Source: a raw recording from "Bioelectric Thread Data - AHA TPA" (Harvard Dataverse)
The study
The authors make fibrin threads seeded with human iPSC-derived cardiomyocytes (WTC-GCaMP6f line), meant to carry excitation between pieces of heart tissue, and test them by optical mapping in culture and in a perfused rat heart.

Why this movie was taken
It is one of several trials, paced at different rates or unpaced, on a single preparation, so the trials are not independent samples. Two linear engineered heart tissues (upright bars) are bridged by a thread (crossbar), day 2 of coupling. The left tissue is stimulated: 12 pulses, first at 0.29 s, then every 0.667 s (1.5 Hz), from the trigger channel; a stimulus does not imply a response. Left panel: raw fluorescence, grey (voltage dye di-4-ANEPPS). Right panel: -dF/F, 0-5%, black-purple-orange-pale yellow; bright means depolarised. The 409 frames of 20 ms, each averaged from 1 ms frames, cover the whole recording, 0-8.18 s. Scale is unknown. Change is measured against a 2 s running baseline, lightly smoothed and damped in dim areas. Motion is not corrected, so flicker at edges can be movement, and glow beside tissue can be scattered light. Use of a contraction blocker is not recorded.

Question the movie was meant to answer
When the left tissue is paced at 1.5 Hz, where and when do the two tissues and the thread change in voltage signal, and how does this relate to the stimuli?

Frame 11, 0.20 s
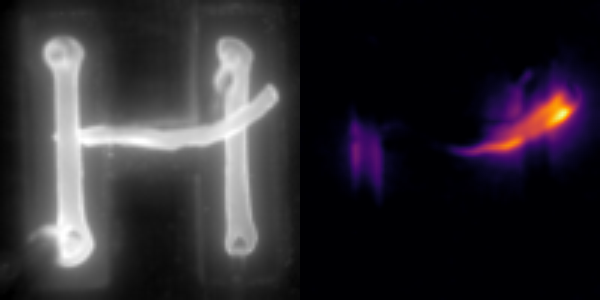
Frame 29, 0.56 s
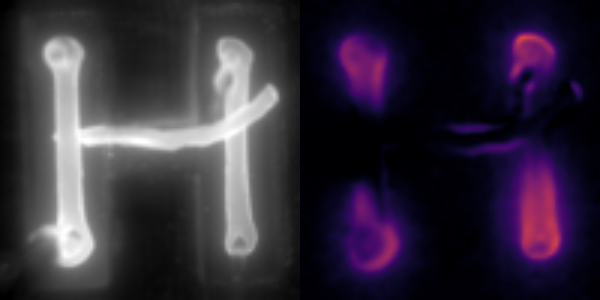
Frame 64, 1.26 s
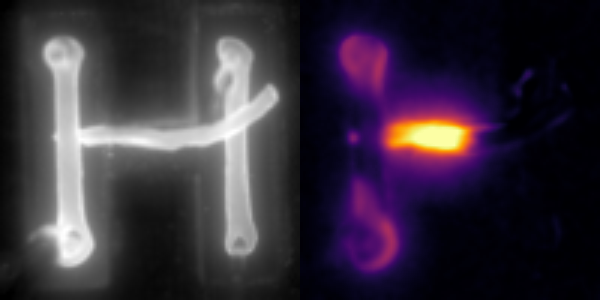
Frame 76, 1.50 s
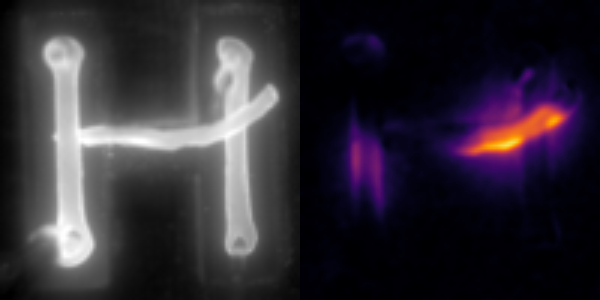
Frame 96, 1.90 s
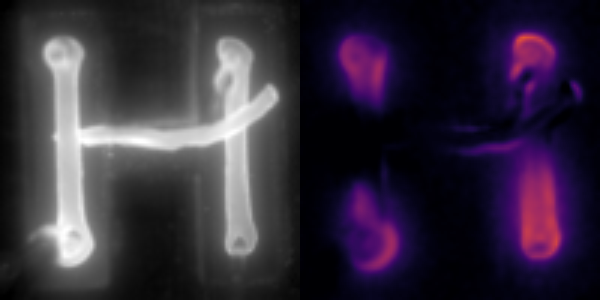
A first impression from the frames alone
The whole chain slips by about 50 ms against the stimulus train over eight pulses. Frames about 5.37 to 5.40 s apart look nearly identical (0.20/5.59, 0.92/6.30, 1.38/6.78, 1.62/7.00, 2.79/8.18 s), in the left wave as well as the thread. Eight pulse intervals are only 5.33 s. The firing times in the notes also give pulse-to-thread latencies rising from about 0.77 s to 0.83 s over six transfers. Because the left wave slips too, most of the drift seems to arise upstream of the junction, so the late creep in junction delay is only part of it. Readings: capture latency or left-tissue conduction slows with sustained fast pacing; the left tissue runs at its own slightly slower rate and is not captured; or camera and trigger clocks differ by about 1%. The 2:1 ratio would survive the first and third readings, but stimulus capture would need rechecking under the second.

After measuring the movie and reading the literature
Paced heart-tissue chain slows, mostly at thread junction
In one preparation paced at 1.5 beats per second, the electrical wave reached the thread about 5-6 milliseconds later with every pulse in all three recordings, and an estimated two-thirds or so of that growing delay arose where the left tissue meets the thread.

What could not be tested comes first. No trial was paced in the dark, light was not varied, the 1 ms recordings were unavailable, and all movies come from one preparation. The cause of the slowing is therefore untested. What can be judged is whether it exists and where it arises.

It exists. In 5 of 5 paced movies, excitation reaches the thread later with each pulse: 5.9, 4.7 and 5.2 ms per pulse at 1.5 Hz, 2.2 and 2.5 at 1 Hz. In this movie that is about 42 ms over eight pulses. The reader's 50 ms includes about 13 ms from frame labels that appear stretched by 409/408 (inference). Averaging to 20 ms frames cannot have produced it: simulated recordings with no slip returned none, and a 5 ms slip returned 5.01.

It does not affect the whole chain equally. The lower left end slips only 1 ms per pulse, the upper left 3, the thread 5.2; whole-region repeat lags agree. Different slips in one movie exclude a simple clock error. The left tissue is captured: it keeps the stimulus period at both rates, but unpaced fires about every 2.9 s.

Most of the delay arises around the left-tissue-to-thread junction, not upstream as the reader proposed. Interpolating between left-bar sites above and below, the junction adds 79, 66 and 62% in the three 1.5 Hz trials (bounds 50-91%), and 74 and 67% at 1 Hz. It is an estimate, since thread glow spoils pixels at the junction. The upstream part, 38% here, is real.

Along the thread, transit is constant at 1.5 Hz in this movie (447-449 ms), and thread start and end slip equally in 3 of 3 trials. At 1 Hz this fails: in 2 of 2 trials slip grows along the thread and transit lengthens by 6-7 ms.

Sustained pacing is my favoured cause, at about 65%. The junction creeps about 5-7 ms per second at 1.5 Hz, under 2 at 1 Hz, and not detectably in one unpaced movie under the same kind of recording (-1.3±1.4 ms/s, four beats). Against it, total slip at the right tissue is not very different per second between rates (about 6 in one 1 Hz trial, 8-9 at 1.5 Hz), and delay falls back between recordings (2 of 2 successive pairs), as a light effect would also predict.

The record does not report this and no source paper was found. The nearest paper opened, PMC12477673, notes ratio coupling and one or more cases of progressive coupling delay between engineered tissue and host heart. What is left is a localised example in one preparation, and a caution against quoting one fixed junction delay.

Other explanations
1. CLOCK ERROR as the cause of site-dependent slip: about 2%. It would give one fraction everywhere; 046 has about 0.16% at the lower left and 0.8% at the thread. The label stretch (inferred) does explain about a quarter of the quoted size.

2. LEFT TISSUE FREE-RUNNING: under 2%. It follows both 1 Hz and 1.5 Hz; unpaced period is about 2.9 s.

3. CAPTURE LATENCY slowing: real but small, 0.6-1.0 ms per pulse at 1.5 Hz, at most about 20% of thread slip.

4. LIGHT OR DYE effect during exposure: about 30% as main cause or necessary partner. For: light starts with each recording; thread-start latency drops back between trials (871 to 804, 852 to 788 ms; 2 of 2 successive pairs); total slip per second differs only modestly between rates; thread transit lengthens at 1 Hz. Against: unpaced 033 under light shows no creep at the junction (mid-left to thread -1.3±1.4 ms/s) or thread (0.07±0.16 ms/s) over four beats, while the junction alone creeps about 4.7-7 ms/s at 1.5 Hz and about 1.6-1.7 ms/s at 1 Hz (derived). Light combined with pacing is untested.

5. BLEACHING, GAMMA OR 20 ms AVERAGING: about 1%. The simulation recovers zero slip when none is put in, and two timing methods and a region-lag method agree.

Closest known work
PMC12477673 (passages opened), the nearest: human engineered heart tissues in rabbit myocardium couple at 2:1 to 4:1, and in at least one preparation a Wenckebach-like progressive increase of coupling delay was seen. Same: ratio coupling and growing delay at a weak tissue boundary. Differs: beating host heart, field-effect coupling proposed without gap junctions, calcium signal. Left as new: a site-by-site account of where delay accumulates in a thread-bridged chain, in one preparation.
PMC4585316 (passages opened): slow conduction in stem-cell cardiomyocyte strands; no block and no beat-by-beat creep in the passages read.
PMC3790875 (passages opened): di-4-ANEPPS in crustacean neurons, minutes to hours; bears on the light rival only.
PMC10154624 (search listing only, not opened): AV-node and Purkinje-junction delays.
AV-nodal fatigue is recalled from memory; a check found no paper on it.

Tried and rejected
Sites on the left bar facing the thread (y 136-148 and the larger mid-left box) gave slopes with errors of about 7-13 ms per pulse at 1.5 Hz because of alternating thread glow; replaced by interpolation. Odd and even beats were then fitted separately to remove that alternation; the junction share stayed 59-80%. Comparing labelled times directly was rejected because of the label stretch. An earlier claim that the thread adds no delay was narrowed to 1.5 Hz after the 1 Hz trials contradicted it. The right junction was rejected as the main source at 1.5 Hz (about 0.1-0.6 ms per pulse from thread end to lower right); in 043 at 1 Hz it adds 1.3.

